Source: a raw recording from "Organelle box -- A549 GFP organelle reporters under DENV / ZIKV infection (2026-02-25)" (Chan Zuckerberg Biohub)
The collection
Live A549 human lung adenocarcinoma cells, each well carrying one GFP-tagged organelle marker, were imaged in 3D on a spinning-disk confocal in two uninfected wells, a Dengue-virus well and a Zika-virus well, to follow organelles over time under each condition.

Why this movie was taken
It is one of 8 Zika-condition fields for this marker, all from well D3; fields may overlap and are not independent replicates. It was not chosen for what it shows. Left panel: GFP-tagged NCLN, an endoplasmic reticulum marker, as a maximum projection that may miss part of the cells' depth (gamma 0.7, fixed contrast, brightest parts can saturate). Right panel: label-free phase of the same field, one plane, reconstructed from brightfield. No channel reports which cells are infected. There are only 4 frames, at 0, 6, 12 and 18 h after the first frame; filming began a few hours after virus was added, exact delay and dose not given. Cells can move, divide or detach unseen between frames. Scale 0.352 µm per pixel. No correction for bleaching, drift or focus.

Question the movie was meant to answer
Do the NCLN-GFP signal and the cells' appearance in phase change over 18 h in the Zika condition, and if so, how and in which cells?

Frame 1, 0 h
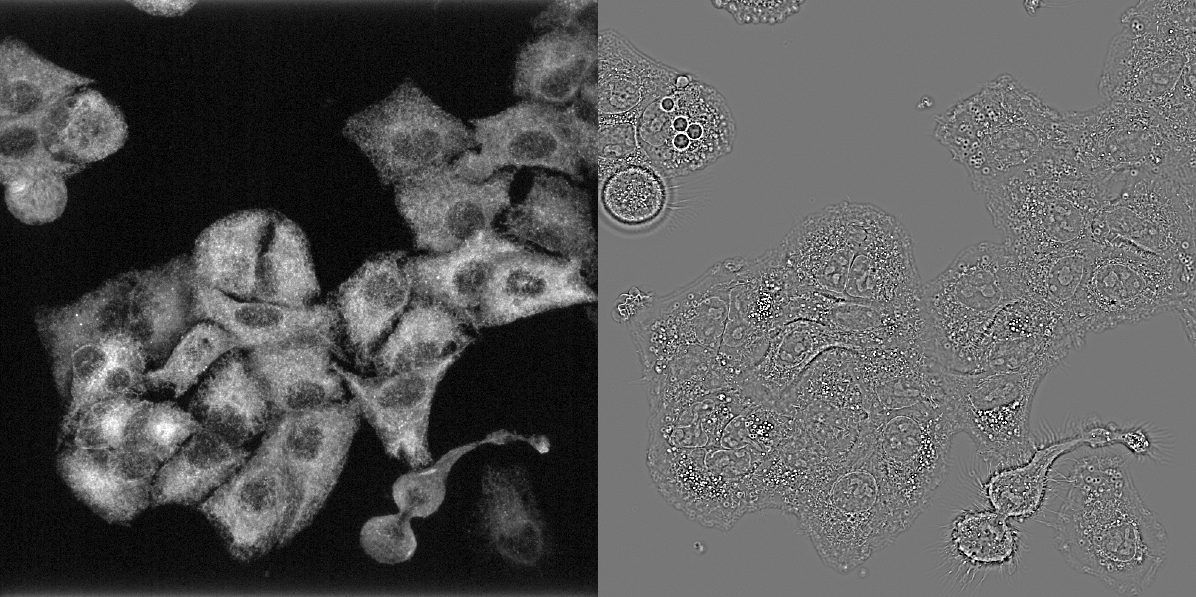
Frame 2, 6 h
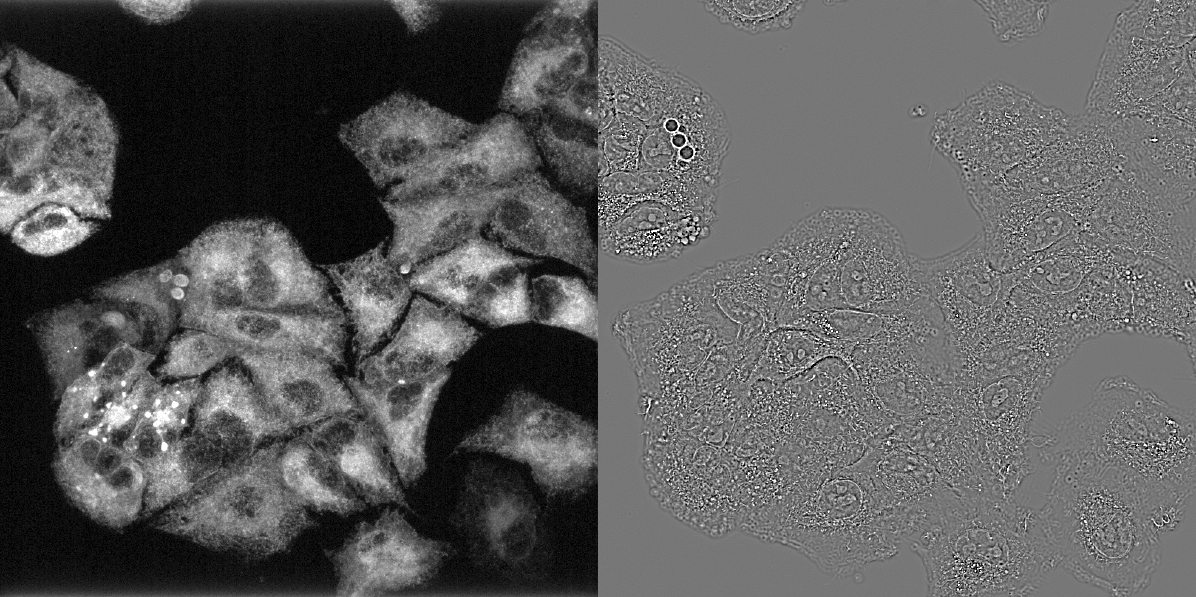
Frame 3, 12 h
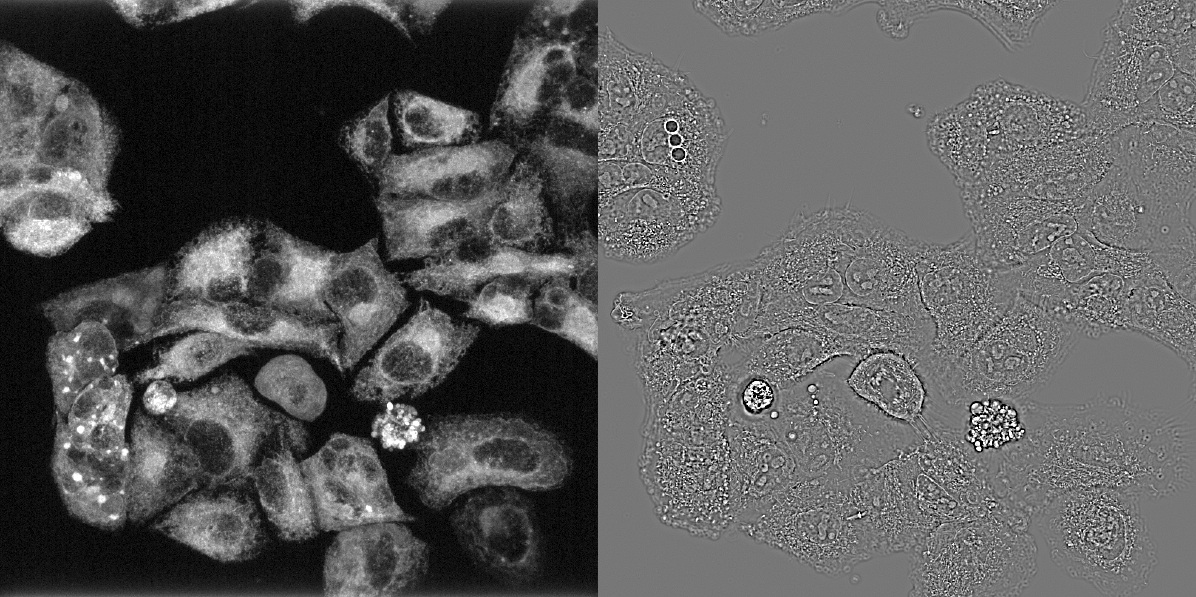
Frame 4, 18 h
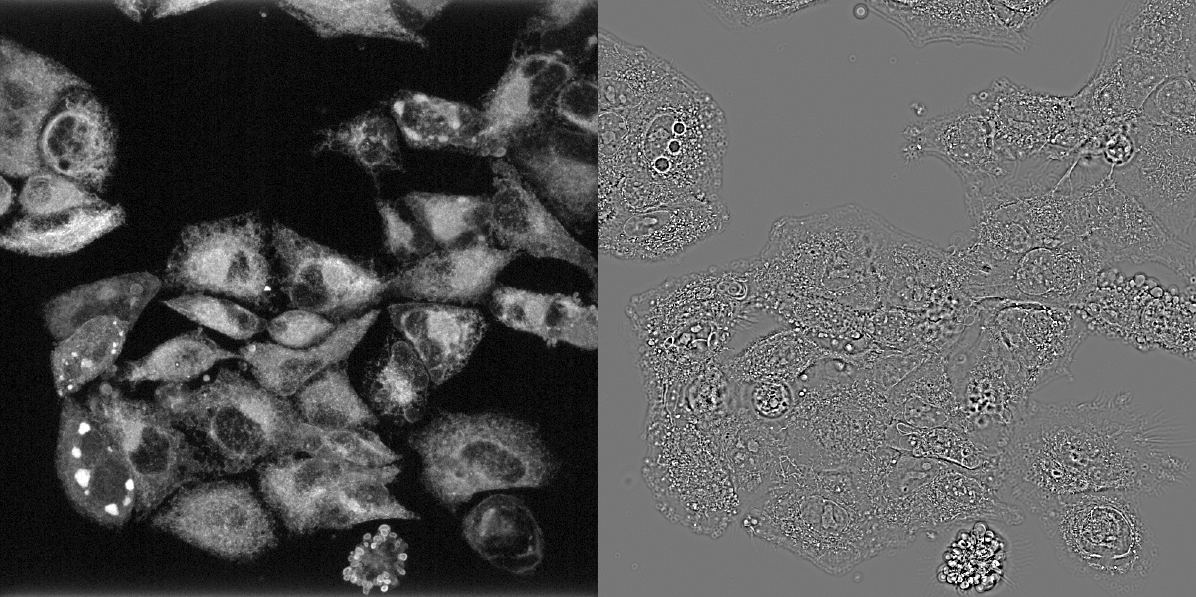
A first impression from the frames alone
Nuclei appear to become lobed around a central ER mass within 6 h, possibly after a division. Seen: at 12 h one spread cell here has a single smooth oval nucleus with a dense NCLN rim, next to a bleb cluster. At 18 h two touching cells sit here. Each has a compact NCLN mass, ragged outer ER and dark lobed regions, outlined by thin NCLN rims, that curve around the mass. In both cells these regions lie largely toward the shared contact. Known: flavivirus replication membrane can gather beside the nucleus and be associated with its deformation. Inference: a growing ER mass could indent the nucleus. Alternatively, the 12 h survivor divided unseen and its daughters rebuilt lobed or fragmented nuclei around ER that was not cleared from the chromosomes. The second route would link mitosis to the ER phenotype, and the notes do not consider it. Unseen migration of a neighbour into the site is also possible, and the lobes could be vacuoles rather than nucleus.

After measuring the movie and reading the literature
Zika-well cells show lobed nuclei around ER masses
In one place in a Zika-virus well, two touching cells that replaced one oval-nucleus cell show dark, probably nuclear, lobes around a dense clump of endoplasmic reticulum; a division is somewhat more likely than not, and whether the clump, the division or both shaped the nuclei cannot be told from four frames.

What cannot be tested comes first. There is no DNA, lamin or viral marker, no image between the 6 h frames and no unprojected stack. So nuclear identity, infection, division and cause all remain inferred.

What is seen is limited to one site. At 12 h one spread cell has a smooth oval nucleus, an ER mass and a bleb cluster beside it. At 18 h, 2 of 2 touching cells there have a dense NCLN mass with rimmed dark areas curved around it. Most of these areas are near nuclear brightness; the smallest is dim. A maximum projection could draw ER folds across one intact nucleus and make it look split, and phase shows only one granular plane, so apparent lobes may exaggerate the true shape. At 6 h a cell at this site already looked scalloped, so the change may not be strictly new.

Division is somewhat more likely than not. The pair together holds 1.16 times the 12 h signal. But the split is 63:37, the two differ in brightness, and a small daughter of a rounded neighbour could give the same total.

The cause is unsettled. Indentation by the mass leads because 1 of 2 cells in a right-edge pair went from crescent to lobes with no visible division, and a top-right cell kept lobes over three frames. Several results oppose it: the target cell already had an equally bright mass beside a smooth nucleus at 12 h; Zika_7 cells have masses without multilobed nuclei; a Zika_4 cell lost its dark lobes; the other right-edge cell had two dark areas by 6 h; and division of the top-right cell is not excluded. A joint effect of division and mass is therefore a live alternative. The facing arrangement is not special: 2 of 2 uninfected sister-like pairs also have nuclei near the shared border, with no clear lobing.

Repeats are weak. I marked single cells in 2 of 2 other Zika fields and 1 of 1 Dengue field, none clear in 2 uninfected fields, but the repeats are milder, one control field had three doubtful cells, and no denominators were counted. No wider group is claimed.

Zika-induced one-sided ER clustering at the MTOC in A549 cells is known (PMC13288479), as is toroidal ER condensation (PMC8699624). Vimentin at the hollow of dysmorphic nuclei is known without virus, and mitotic errors in infected progenitors are known. What may be left as new is a multilobed appearance around the mass in one probable sister pair. The literature search was limited and passage-level. Minute-scale imaging with DNA, lamin and infection markers would decide.

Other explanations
1) Division with excess ER shaping nuclei as they reassemble: about 25%. For: target lobes appear across a likely one-to-two change though the mass was there before; 2 of 3 lobed sites in the main movie follow a likely division. Against: 1 right-edge cell became lobed later; masses lie outside the lobes; 2 uninfected pairs give only an uninfected baseline. 2) Multipolar or faulty mitosis: about 8%. For: reported in Zika-infected neural progenitors. Against: few mitoses seen in infected astrocytoma cells were normal; no DNA channel. 3) Vacuoles, death-related blebs, or ER folds projected over an intact nucleus: about 15%. For: dim smallest area, vanishing areas in Zika_4, blebbing of the right-edge pair at 18 h. Against: larger areas near nuclear brightness, rimmed, and no other nucleus seen. 4) Separate question, origin of the second cell: arrival of a neighbour, a daughter of the rounded 12 h cell about 36 µm away, or re-spreading of the bleb cluster, together about 40%. The signal total argues against a full-size arrival, not against a small daughter; unequal brightness favours this rival. 5) Ordinary A549 variation: not excluded by two control fields, where 3 doubtful cells were marked in one.

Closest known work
Nearest opened: PMC13288479 (passages): in A549 cells Zika replication vesicles and modified ER cluster on one side of the nucleus at the MTOC, within a vimentin cage. Same cell line and a similar mass; lobed nuclei and division are not in the passages read. PMC8699624 (passages): Zika condenses the ER into a toroidal compartment associated with the centrosome by 24 h; the few mitoses seen had normal spindles and cytokinesis; other cell line. PMC13517270 (passages): toroidal compartment beside the nucleus. PMC7708840 (passages): dense crescent-shaped central ER. PMC5180086 (passages): live abnormal mitoses and micronuclei in Zika-infected neural progenitors; no ER label in passages read. PMC11647624 (passages): vimentin at the hollow of dysmorphic, including lobulated, nuclei in uninfected cancer cells. PMC9640912 (passages): live ER reporter in Dengue. PMC5303270 and PMC7773337 seen in searches only, not opened. Left as possibly new: multilobed appearance around the mass in a probable sister pair, at 1 site.

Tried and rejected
Field-wide unevenness of NCLN (CV of smoothed foreground, 0 to 18 h) did not separate wells: main 0.46 to 0.50, Zika_7 0.46 to 0.48, Zika_4 0.50 to 0.50, uninfected 0.47 to 0.41 and 0.49 to 0.47, Dengue 0.45 to 0.47; it was not validated on a visible case. Threshold segmentation merged cells, so hand outlines were used. One 'background' polygon in a check overlapped a cell and was discarded. Tile counts were shuffled but not truly blind, had no denominators, and were partly downgraded on review. My first draft put more weight on the top-right cell as lobing without division; the frames do not exclude a division there.

